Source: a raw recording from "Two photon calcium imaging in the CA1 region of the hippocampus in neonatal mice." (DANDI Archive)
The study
The authors image hippocampal CA1 in unanaesthetised, head-fixed mouse pups 5 to 12 days old, usually recording spontaneous movements at the same time, to ask how pyramidal cell and interneuron activity relates to the pup's own movements and whether this changes with age.

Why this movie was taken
It is one recording of many across pups and ages, not chosen for its content, and may be uneventful. Wild-type pup, postnatal day 6, spontaneous activity, no stimulus; pyramidal cell layer. One grey panel shows GCaMP6s, virally expressed in pyramidal cells and interneurons (not distinguished here); brightening reports calcium rises. The clip runs 0-59.75 s, 216 frames about 0.28 s apart, each averaging 3 raw frames, so fast events are blurred. Pixels are nominally 1 µm; enlarged 2x, lightly smoothed, edges trimmed, fixed contrast, gamma 0.8. The authors motion-corrected it, but body movements can still shift the focal plane; no bleaching correction is stated. The pup itself is not shown. Recorded movements: long at 4.3-5.9, 7.9-10.7 and 12.0-49.1 s; unclassified at 58.1-59.8 s.

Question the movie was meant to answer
Which cells, if any, change in brightness, when, and does this bear any relation to the recorded movements?

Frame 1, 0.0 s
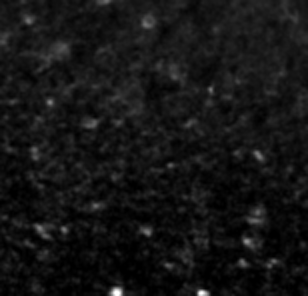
The CA1 network of this six-day-old pup looks mostly quiet at the start: most of the tissue sits at a low GCaMP6s signal, and only scattered cell bodies and small fragments stand out. One frame cannot tell whether those brighter cells are firing, carry more sensor, or have a higher resting calcium level. A few are rings with a dim centre, as expected when GCaMP6s fills the cytoplasm around a nucleus that largely excludes it; the smaller spots are probably dendrites or the caps of somata cut at their edge.

The layer is packed with pyramidal cell bodies, with interneurons among and around them, so the dark areas probably hold many silent or weakly labelled neurons. When a neuron fires, calcium enters through voltage-gated channels and the sensor brightens, then fades over about a second or more, outlasting the spikes. In other work on neonatal rodents, twitches and limb movements send sensory feedback that often triggers hippocampal activity, while GABAergic circuits are still maturing.

The recording asks whether cells brighten around the pup's movements, the first at 4.3 s. No movement is recorded now, so this frame gives a provisional resting baseline. Later, a true response should raise calcium in particular cells, whereas a focal shift would change many structures together.

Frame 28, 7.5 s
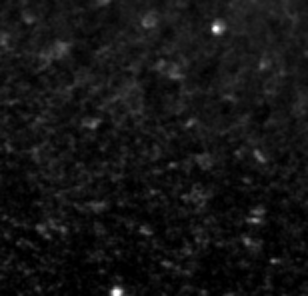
CA1 neurons are now producing calcium transients, some singly and some together around the first movement. One cell at the lower edge holds its GCaMP6s signal for about two seconds and then loses it by 5 s, while its equally bright neighbour stays bright; several other somata also fade over the first two seconds. They were probably clearing calcium from earlier firing, so my "resting" baseline included active cells. Near 2.8 s, before any movement, a soma in the upper middle brightens briefly along its lower edge.

At 4.7-5.0 s many structures change together, so tissue displacement probably dominates there. From about 5.3 s, a second into the movement, one upper-field soma brightens; it peaks near 6 s and has nearly faded by 7.5 s. About ten sites, mostly on the left and in the lower half, rise modestly with it and are fading by 7.5 s. The fine texture between cells is by then much as before the movement, so modest calcium entry is likelier than refocusing.

A second upper-field soma, barely visible before, lights up at 6.9 s, about a second after the movement ends. Delayed sensory feedback could drive it, but spontaneous firing fits equally well.

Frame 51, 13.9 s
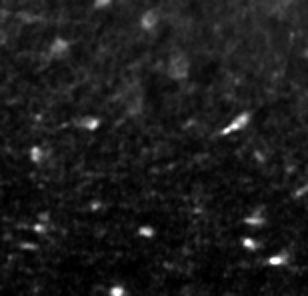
A scattered group of CA1 neurons raises its calcium around the second movement, more strongly than around the first. At 8.6 s these cells are still dim and the soma that fired at 7.5 s is fading. From 8.9 to 9.7 s, starting about a second after the movement's onset at 7.9 s, some fifteen to twenty sites, mostly in the lower half, brighten together; several are the cells that rose modestly near 6 s. Many remain visible in the 11.7 s pause, and about a dozen sites brighten further by 13.9 s, two seconds into the long movement. There a tapered cell, barely visible at 9.7 s, lights up along its soma and probably its proximal dendrite.

The focal plane also moved, since the ring-shaped soma shows a side process at 9.7 and 12.8 s. Yet a nearby rod-like structure and the bottom-edge cell change little, the texture between cells soon returns, and the group stays about three times brighter than before, so calcium entry probably accounts for most of the rise.

The delay may suit sensory feedback. In anaesthetised P5-6 rats, however, a somatosensory stimulus evokes a hippocampal sharp wave in about 0.19 s (PMC10217913), so a one-second lag would need feedback accumulating over the movement, or another shared drive. Some responders may be interneurons, but the sensor cannot tell.

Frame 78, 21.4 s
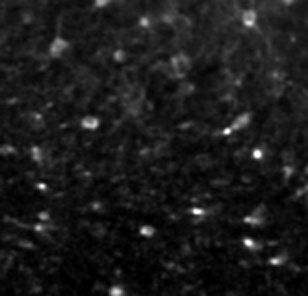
The CA1 cells recruited at 9.7–13.9 s let go of only part of their calcium while the pup keeps moving, and other neurons join them. By 18.9 s the tapered soma has lost about half its signal and several lower responders a third or more, yet most stay roughly two to four times brighter than before the second movement. Continued firing at a lower rate, or repeated brief bouts, may sustain them.

From 19.2 to 19.7 s the tissue jumps and the tapered soma swells, so that brightening mixes displacement with possible firing. As the tissue settles by 20.0 s, a small soma lights up at the site of the rod-like structure below the tapered cell, and a previously invisible one in the upper field appears as a ring and then starts to fade. Their neighbours look much as at 18.9 s, so new calcium entry is likely.

A ring-shaped soma with a process near the upper edge then brightens steadily from 20.6 to 21.4 s while the texture between cells holds, so it is probably firing too. The bright bead on the tapered cell's process is less secure and could reflect displacement, firing, or both.

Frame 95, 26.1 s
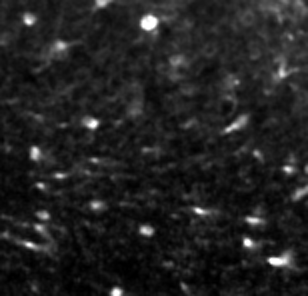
Three CA1 neurons probably start new calcium transients while the tissue slides out of its earlier plane and back. From 22.2 to 23.9 s, steady and recently active cells dim together, as expected if movement carries them partly out of focus. The ring-shaped soma near the upper edge with a process declines smoothly over about a second and a half, after its gradual rise, a course that suits calcium clearance at least as well as displacement. The small soma below the tapered cell also fades, consistent with clearance.

The lowest cell of the right-hand group then brightens from 24.2 to 25.3 s while the cell just above it barely changes and the tissue is still displaced, favouring new calcium entry. A soma near the upper edge also strengthens by 25.3 s, and a small upper-middle soma rises at 25.0–25.3 s and is fading by 26.1 s.

From 25.6 s the tissue returns toward its earlier plane: the bottom-edge cell regains its brightness, the upper-edge soma becomes a large, filled disc and thin processes appear. Refocusing therefore explains much of the many rises at 26.1 s, which are not secure evidence of a population burst.

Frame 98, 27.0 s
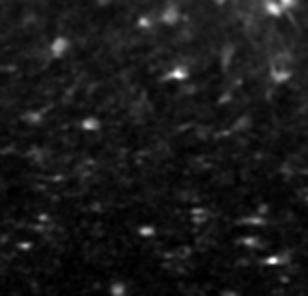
CA1 tissue is being displaced by the pup's continuing movement, and this hides most of whatever the neurons are doing. Through 26.7 s the same cells stay recognisable and many dim gradually. By 27.0 s, within a single frame, several somata vanish while others appear near the upper edge. GCaMP6s normally takes much longer to fade, so an abrupt loss across so many cells means they left the imaged plane.

The tapered cell nearly disappears in this step along with its neighbours, so its calcium has not necessarily fallen. The bright soma with a process in the upper field appears where only a faint ring lay at 26.7 s. It may be firing, but refocusing explains it equally well.

The large disc near the upper edge becomes a ring by 26.7 s, as if the plane slid from cytoplasm into the nucleus. This weakens my earlier suggestion that firing filled it. The lowest right-hand cell stays bright, consistent with calcium still being raised.

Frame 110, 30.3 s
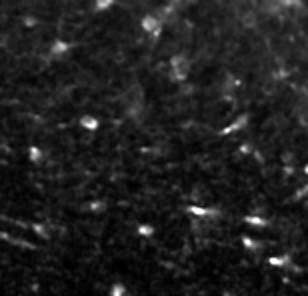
Two CA1 neurons probably fire in succession in the upper field during the long movement. The soma with a process, ambiguous at 27.0 s, brightens further by 27.5 s. By 29.2 s it has lost about a quarter of that peak while the steady ring-shaped soma is unchanged, and at 30.3 s only a faint ring remains. That fast rise and slower decay now favour calcium entry and clearance over the refocusing I thought equally likely. As it fades, a neighbour appears faintly at 28.6 s and is clearer by 29.7 s, probably a weaker transient.

An elongated process at the lower left margin follows a similar course, bright by 28.1 s and then fading, as if a dendrite or slender cell had fired. From 29.7 to 30.3 s the tissue slides partly back toward its earlier plane and many cells brighten together, among them the elongated cell left of the right-hand group, the tapered cell and the bottom-edge cell, so refocusing accounts for much of their rise. A small soma below the tapered cell lights up only at 30.3 s, possibly a new transient. These staggered changes suggest sparse activity, with no tight link to movement onset.

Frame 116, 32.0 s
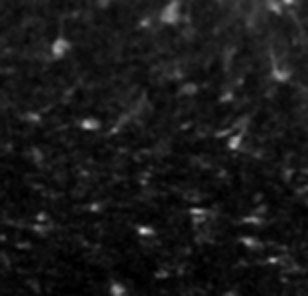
Two more CA1 cells probably fire within about a second of each other, well into the long movement. Beside the steady ring-shaped soma, a slanting process joined to a broad, dim body emerges at 30.6 s, is brightest around 31.1–31.4 s and then fades, as if calcium rose in a neuron and its proximal dendrite. A small soma just below the tapered cell appears at 31.1 s and strengthens through 31.7 s. Most neighbours hold their shape until 31.4 s, so calcium entry is likelier than refocusing for both rises. The other small soma, first seen lit at 30.3 s, stays bright to about 31.1 s, which supports a transient there.

The tissue then shifts: the right-hand group dims from 31.7 s, and by 32.0 s unfamiliar somata and processes appear near the upper edge. The process's fade is therefore partly displacement, and the newcomers are not evidence of firing. Both rises come some 19 s after movement onset, so they could be spontaneous or feedback-driven.

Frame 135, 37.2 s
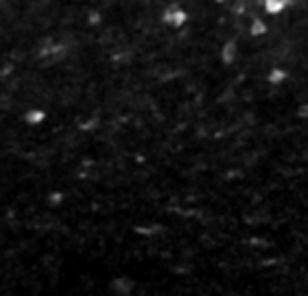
Sparse CA1 firing probably continues deep into the long movement, until tissue displacement hides most of the cells. The small soma just below the tapered cell is still bright at 32.0 s but fades by 32.8 s while the tapered cell stays recognisable, which supports the transient I proposed. A soma near the left margin jumps at 33.4–33.6 s and is weak again by 34.5 s, but the right-hand, bottom-edge and ring-shaped cells brighten in the same step, so refocusing explains much of its rise.

From 34.7 to 35.3 s two earlier-active cells brighten together: the upper-middle soma that fired at 27.5 s, and the small soma at the rod-like structure, last bright around 21 s. Both were dim at 33.4–33.6 s in nearly the same plane, so new bursts of calcium entry are likely.

From 35.6 to 37.2 s the lower cells dim together, the ring-shaped soma shrinks to a sliver and new somata appear near the upper edge, so the plane has probably shifted. The left soma that brightens by 36.4 s and the abrupt fade of both active cells therefore remain ambiguous. The scattered timing again argues against a movement-locked population burst.

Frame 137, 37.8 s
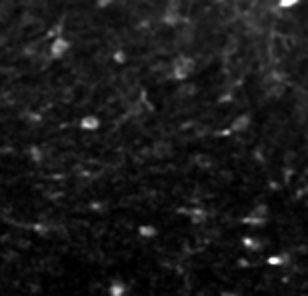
CA1 tissue is sliding back toward its earlier plane as the pup keeps moving, so most of these changes reflect which cells are in focus, though two cells probably fire as well. The ring-shaped soma reopens from a sliver at 37.2 s to a filled cap at 37.5 s and a ring with a dim centre at 37.8 s, as if the plane moved from the cell's edge toward its nucleus. Over the same two frames the right-hand group and the bottom-edge cell return, while several somata near the upper edge vanish and thin processes, probably dendrites, appear there.

The left soma I left ambiguous at 36.4 s drops sharply by 37.5 s, too fast for GCaMP6s decay, so displacement probably explains much of its brightness. The lowest right-hand cell ends almost twice as bright as in a similar plane at 32.2 s, while the cell above it only regains its earlier level, so new calcium entry is likely in the lowest cell alone. A small upper-field soma, where one fired at 20.0 s, also reappears from 37.5 s although it was invisible at 33–35 s. No movement-related population burst can be inferred.

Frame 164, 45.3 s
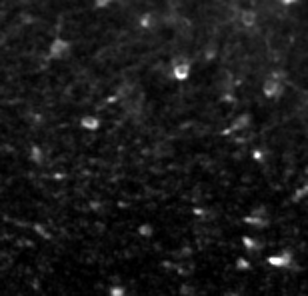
Several CA1 neurons probably fire in turn late in the long movement. The lowest right-hand cell brightens further to a peak by 38.6–38.9 s while its neighbours dim, so calcium entry clearly dominates its rise. The small soma at the rod-like structure below the tapered cell, dim until 40.6 s, is bright at 40.9 s, peaks near 42.5 s and is fading by 45.3 s. The soma just left of the lowest cell follows by 42.5–42.8 s, as does one in the upper right, beside a process.

The plane shifts from about 40.9 to 44.5 s, when the ring-shaped soma becomes a filled cap, so the exact timing and size of these rises are uncertain. By 45.3 s the ring and tapered cell again look much as at 37.8 s, yet these cells remain brighter, supporting real calcium rises. The upper-middle soma, a bright ring from 44.7 s, has probably fired for at least the third time, after 27.5 and 35.3 s. Starting over 26 s after movement onset, these staggered rises could reflect continuing feedback or spontaneous firing.

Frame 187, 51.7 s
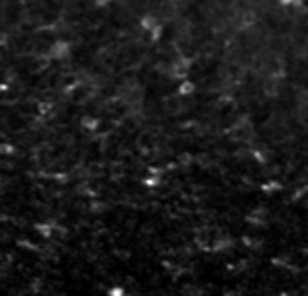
CA1 neurons clear calcium as the long movement ends, then a different scattered set brightens in the pause. The upper-middle soma fades between 46.4 and 49.5 s, and so does the soma left of the lowest right-hand cell, as if their firing had waned.

The small soma at the rod-like structure gives the clearest new transient: nearly faded by 48.4 s, it is rising at 48.6 s and bright at 48.9 s while its neighbours hold their shape, then decays by 51.7 s. It starts about half a second before the movement's recorded end at 49.1 s, so the movement's stopping cannot have triggered it.

The lowest right-hand, ring-shaped and tapered cells, recruited early and bright for much of the long movement, lose a third or more of their signal between 48.9 and 51.7 s. The bottom-edge cell holds steady, so calcium clearance is likelier than a large shift of the plane. Meanwhile a slanting process at lower left and a small soma near the lower edge light up by 50.6 s and then fade; by 51.4 s a central soma and a small upper-middle ring appear. These rises begin one to two seconds after the movement stops, so delayed feedback or spontaneous firing could drive them.

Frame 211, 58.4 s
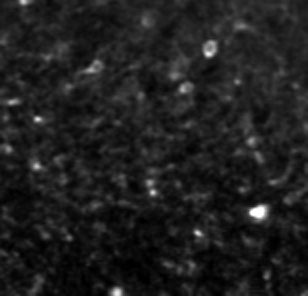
CA1 settles back toward its initial quiet in the pause, then several neurons fire before the next recorded movement. Through 53.9–55.0 s most cells dim, including the upper-middle ring, the left-hand somata and the cells that stayed bright for much of the long movement, as expected if firing wanes and calcium is cleared. The soma left of the lowest right-hand cell, which fired near 43 s, instead brightens again from 52.2 s, peaks near 53.4 s and fades over the next two seconds. The uppermost soma changes outline, so some drift contributes, but the bottom-edge cell holds steady.

The strongest event is a right-hand cell, indistinct at 56.1 s, that rises at 56.4 s and is intensely bright from 56.7 to 58.4 s. Its neighbours change little, favouring a vigorous burst of spikes and large calcium entry. A left-margin soma follows at 57.0 s, a small upper-middle ring by 57.2 s and another upper-field ring at 57.5 s, while the tissue between them keeps its pattern. All four rise 0.6–1.7 s before the movement recorded from 58.1 s, so that movement's feedback cannot have started them; spontaneous firing is plausible, and activity linked to preparing the movement or an undetected twitch is possible.

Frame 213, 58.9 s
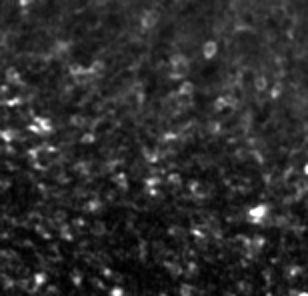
Many CA1 neurons probably raise calcium together just after this movement starts, the best candidate so far for a population burst. Activity was already building, with the upper of two small central cells visible at 58.4 s. By 58.6 s, about half a second after onset at 58.1 s, that cell strengthens and a cluster of neighbours lights up beside the fading left-margin soma. By 58.9 s many more somata, several of them rings, appear across the left, lower and upper-right parts of the field.

The vigorously firing right-hand cell, the bottom-edge cell and the upper ring-shaped soma stay in place, so wholesale replacement of the plane is unlikely. Yet a curved process on the right fades faster than GCaMP6s normally decays, and some somata change outline, so displacement contributes and the number of recruited cells is uncertain.

The short lag fits movement-related feedback; in anaesthetised P5-6 rats a somatosensory stimulus evokes a hippocampal sharp wave in about 0.19 s (PMC10217913). But several cells fired before the recorded onset, so a shared drive that also precedes the movement remains possible. Signal that persists and decays slowly would strengthen the case for firing.

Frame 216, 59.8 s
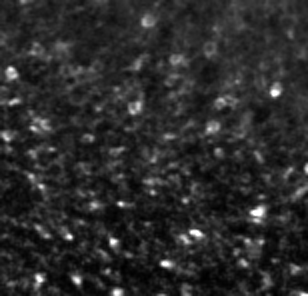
CA1 recruitment peaks a little over a second after movement onset, as one brief burst across the field. Roughly a hundred sites brighten, against fifteen to twenty around 9.7 s, most of them within about half a second centred near 58.8 s and with no consistent order from one side of the field to the other. A minority join later: a slender soma in the lower middle, the upper-right soma and one near the upper-left margin strengthen by 59.2 s, and two more lower cells by 59.5 s. These sustained rises, while the vigorous right-hand cell and bottom-edge cell stay fairly steady, favour calcium entry over brief displacement.

The left-hand cluster fades and the upper ring-shaped soma that fired before the movement dims smoothly, as if their calcium were being cleared. The two small central cells change shape as well as brightness, so some drift remains.

This supports my proposed burst. Coordinated rises have now followed all four recorded onsets, weakly after the first and by far most strongly here, which fits sensory feedback. Firing before this onset, much unlinked activity and displacement at each movement leave a shared drive or coincidence open, and the clip ends before most of the late responders' decay can be seen.

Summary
Neurons in this six-day-old CA1 fire sparsely for most of the minute and then together at the end. Spikes admit calcium, GCaMP6s brightens, and the signal fades over a second or more as calcium is cleared. From a mostly quiet field, about ten sites rise modestly near 6 s, around the first movement, and a single soma fires at 6.9 s. Fifteen to twenty sites, several of them the same, rise about threefold from 8.9 s, a second after the second movement begins. Many of these stay raised for much of the long movement and fall back after it ends at 49.1 s. Meanwhile scattered neurons fire in turn, for example at 20.0, 24.2–25.3, 27.5, 31, 34.7–35.3, 38.9 and 40.9 s. Tissue displacement hides or mimics much activity around 5, 19.5, 22–27, 32, 35.6–37.5 and 41–44.5 s. At least four cells fire between 56.4 and 57.5 s, and roughly a hundred sites follow within about half a second of 58.8 s. The bottom-edge cell stays in place throughout that burst, so firing probably explains much of it.

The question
The movie answers this partly. Individual neurons clearly change brightness. The clearest cases are the small soma at the rod-like structure (20, 40.9 and 48.6 s), the upper-middle soma (27.5, 35 and 44.7 s), the lowest right-hand cell (38.9 s) and the right-hand cell (56.4 s). Coordinated rises follow all four movement onsets, about a second after the first two and half a second after the last. Only those at 9 s and 58.6 s, however, stand out from changes at arbitrary times. The early responders' sustained signal and its fall after 49 s also suggest a link to movement. Against a simple sensory response, cells fired before the last movement and in the pauses. In another recording from this pup a larger burst built up about four seconds before the nearest recorded movement, so bursts do not always need one. With four movements and persistent focal shifts, a relation is suggested but its direction is not established.

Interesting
1. The right-hand cell fires 1.7 s before the movement recorded from 58.1 s, and at least three others follow before onset. They could be early-recruited cells, part of a drive that also produces the movement, or coincident. I am confident they fired, but not that they predict movement. Many movement-aligned trials, muscle recordings and an interneuron label would test this.

2. The final burst recruits most cells within about half a second, with no consistent spatial order, after a slower build-up of individual cells. This suits a shared input or rapid local recruitment better than a wave crossing the tissue. My confidence is moderate, because a frame lasts 0.28 s and some drift remains. Faster volumetric imaging, and sensory block to test the feedback, would help.

3. A few cells probably fire repeatedly while most neighbours stay dark: the small soma at the rod-like structure (20, 35, 40.9, 48.6 s), the upper-middle soma (27.5, 35, 44.7 s) and the soma left of the lowest right-hand cell (43, 53 s). They might be more excitable, better connected or richer in sensor. My confidence is good for the repeats and low for the reason. A calcium-insensitive reference label would control for focus and expression, and targeted recordings would measure excitability.

